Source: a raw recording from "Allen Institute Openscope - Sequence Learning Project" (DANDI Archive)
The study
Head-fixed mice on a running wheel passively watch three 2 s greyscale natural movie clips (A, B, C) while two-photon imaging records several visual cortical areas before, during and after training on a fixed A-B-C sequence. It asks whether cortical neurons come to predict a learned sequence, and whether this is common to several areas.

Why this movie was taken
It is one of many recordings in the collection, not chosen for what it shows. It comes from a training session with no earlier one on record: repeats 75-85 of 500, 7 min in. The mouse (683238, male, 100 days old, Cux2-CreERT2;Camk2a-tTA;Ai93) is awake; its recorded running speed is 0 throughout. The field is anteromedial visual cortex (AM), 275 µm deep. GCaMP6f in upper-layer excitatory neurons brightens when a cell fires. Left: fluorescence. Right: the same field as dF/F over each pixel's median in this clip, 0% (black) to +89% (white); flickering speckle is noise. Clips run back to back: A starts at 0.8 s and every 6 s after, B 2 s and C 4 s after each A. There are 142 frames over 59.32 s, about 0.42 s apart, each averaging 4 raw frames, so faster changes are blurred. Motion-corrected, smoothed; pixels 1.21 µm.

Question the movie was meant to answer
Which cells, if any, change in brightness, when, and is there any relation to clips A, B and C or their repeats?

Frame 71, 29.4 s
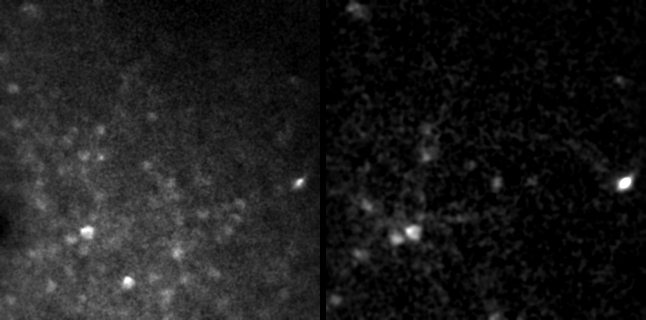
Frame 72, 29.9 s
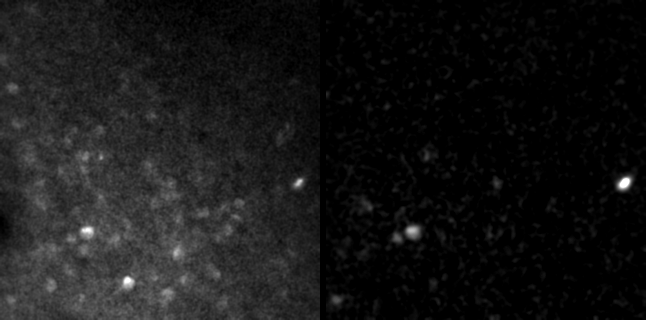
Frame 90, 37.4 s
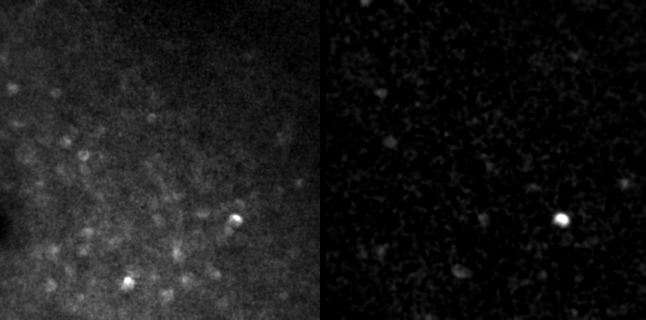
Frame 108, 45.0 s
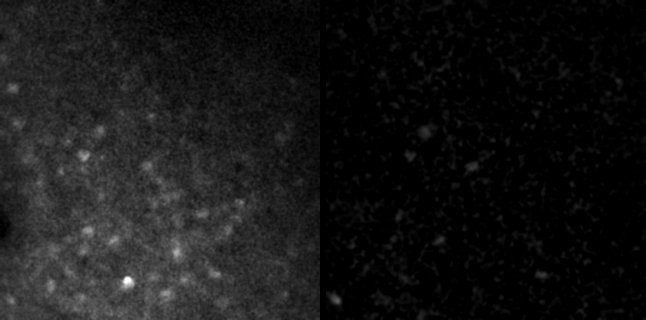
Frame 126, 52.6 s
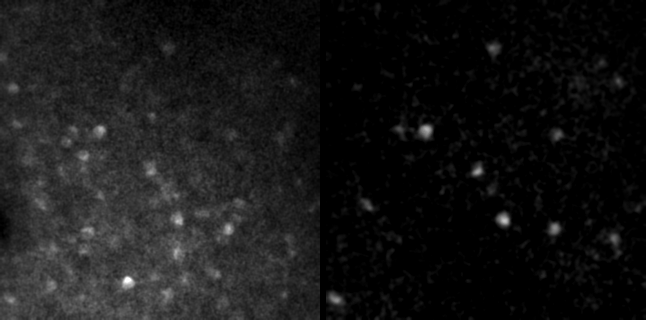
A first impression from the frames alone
A first strong burst, then new firing at the same clip moment on the next repeats. Seen in frames and notes: two neurons that had ignored their clip for several repeats (four earlier Cs, six earlier Bs) give one strong event with a visible process or dendrites. They then fire again near that phase. The right-edge cell returns at 35.3 s, 0.5 s into C. The right-sided cell returns at 45.9 s, 1.1 s into B, and from 52.2 s, 1.4 s into B. Both later stop: the right-edge cell is quiet at 41.2 s and the right-sided cell at 58.5 s. Established knowledge: in hippocampus, a single dendritic plateau can create a new place response (behavioural timescale plasticity). Inference: a burst might briefly write a response to the current images. Alternatives are a slow rise in excitability that reveals existing tuning, or chance. Other bursters (2.9, 4.2, 9.3, 17.2 s) did not return at their burst phase, so this is a minority pattern.

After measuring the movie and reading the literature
Burst-then-return cell was already tuned
Of two mouse visual neurons that seemed to gain a response to one moment of a movie clip after a first strong burst, one had already answered that moment in at least five of eight showings the day before, and the other's return was loose enough to be chance.

The decisive test, bursts across all 500 repeats, cannot be run here. What can be tested is whether the two cells were tuned on neighbouring days, and whether in-phase firing is commoner after bursts than before.

The events are real. The right-edge cell, flat before, brightens at 29.45 s, 0.65 s into C, again at 35.34 s, 0.54 s into C, and then stops. The lower cell begins events 0.6-0.8 s into B at 39.6 and 45.4 s. Its third is looser: a small step 1.4 s into B, with the main rise 0.2 s into C. That third event is longer and fills the dendrites more visibly than the first.

For the edge cell, one of two, the writing account fails. The day before any sequence training, with clips in random order, it answered C in five of eight showings by a strict count, six by threshold, against two or one of 21 others. Its rises cluster at C+0.3-1.1 s (P=0.007). It also fired twice in grey, so selectivity is strong but not complete. The day after, it answered three of ten Cs and none of 19 others, again with gaps, though this is not significant alone (P=0.11). The match across days rests on position and neighbours, since cell shape discriminates poorly. The preference preceded the burst. Why the cell answers on some repeats only is untested.

For the lower cell the cause is open. It answered none of 13 Bs on the neighbouring days. Luck is enough: three of ten Bs against one of 19 others gives P=0.10, for a cell picked from 92.

Across the fixed-order movies, first strong bursts were followed by an in-phase event in 9 of 47 cases, against 7 of 39 in reversed time (P=0.56). Strong events overall gave 12 of 82 after and 13 of 78 before (P=0.72). Power is 62% for an added return chance of 0.2 and 14% for 0.1, so a rare effect would be missed. Two cells fit the described pattern here; a jitter null gives 1.04 (P=0.28).

Processing matters in three ways. The 59 s excerpt makes a burst look like a first one; four-frame averaging limits phase to about 0.4 s; clipping hides the lower cell's true peaks. None of these created the events, which decay like GCaMP while their surroundings stay flat.

The nearest paper opened, PMC8397750, already describes movie responses stable in time and variable in gain, in V1. Hippocampal one-event field formation (PMC13247236) differs in tissue and in producing new tuning. No paper on this dataset was found. What remains is one ordinary unreliable tuned cell and one ambiguous cell.

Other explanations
1. Burst writes a new response (BTSP-like). For: both cells return after a burst with dendritic signal; the lower cell has no known prior B tuning; first-burst returns are slightly more frequent forwards (9/47 vs 7/39). Against: edge cell tuned the day before; pooled difference not significant; the lower cell's third event comes later, whereas CA1 BTSP fields come earlier. The edge cell itself supplies a counter-example the day after: a strong event at 43.3 s after silent Cs is not followed by a response at the next C. Edge about 3%, lower about 5%.
2. Burst re-strengthened an old C response in the edge cell. Not excluded; about 5%; needs all 500 repeats.
3. Chance. Edge: within this movie alone C is 2 of 9 vs 0 of 20, P=0.09, so the case rests on the other day. Lower: B 3/10 vs 1/19, P=0.10, picked from 92 ROIs.
4. Wrong cell matched across days. Shape is a weak test: edge correlation 0.984, but other cells reach 0.96 (median 0.90) after small shifts. Position carries it: whole-field r 0.88 and 0.78, next ROI 29 px away, residual shift 2-4 px. <3%.
5. Motion, neighbour bleed or display: rings flat. <2%.

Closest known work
Nearest, opened in passages: PMC8397750 (Xia et al. 2021). Mouse V1 L2/3 responses to a repeated natural movie are brief episodes, stable in time but variable in gain. Same: a clip-locked moment kept while strength varies. Differs: V1, GCaMP6s, weeks. Left as new: only that one AM cell shows it across three days around sequence training, which is a new place for a known behaviour.

Opened in passages: PMC13247236 (Dorian et al. 2026). Large CA1 calcium events precede new odour fields that shift earlier. Same: large event, then same-moment firing. Differs: hippocampus, task, genuinely new tuning.

Opened in passages: PMC10192216, different stimuli.

Abstracts only: PMC10619982 (movie-fields), PMC12483510 (CA1 field formation), PMC4534383 (shared gain in visual cortex).

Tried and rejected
Cannot be run here and needed for a firm verdict: all 500 repeats, pupil or arousal, direct dendritic recording.
Went against or failed to support my reading: edge-cell events in grey the day before (27.35 and 56.38 s); day-after circular-shift P=0.11; main-movie C preference alone P=0.09; shape matching barely discriminates cells; lower cell shows no prior B tuning; the population cross-day match is only suggestive (same clip moment 12 of 29 onsets the day before and 6 of 12 the day after, but 6 of 21 and 3 of 9 without the edge cell); low power for rare bursts.
Rejected as causes: neighbour or field-wide flicker, saturation for the edge cell.
A first registration run failed and was redone.

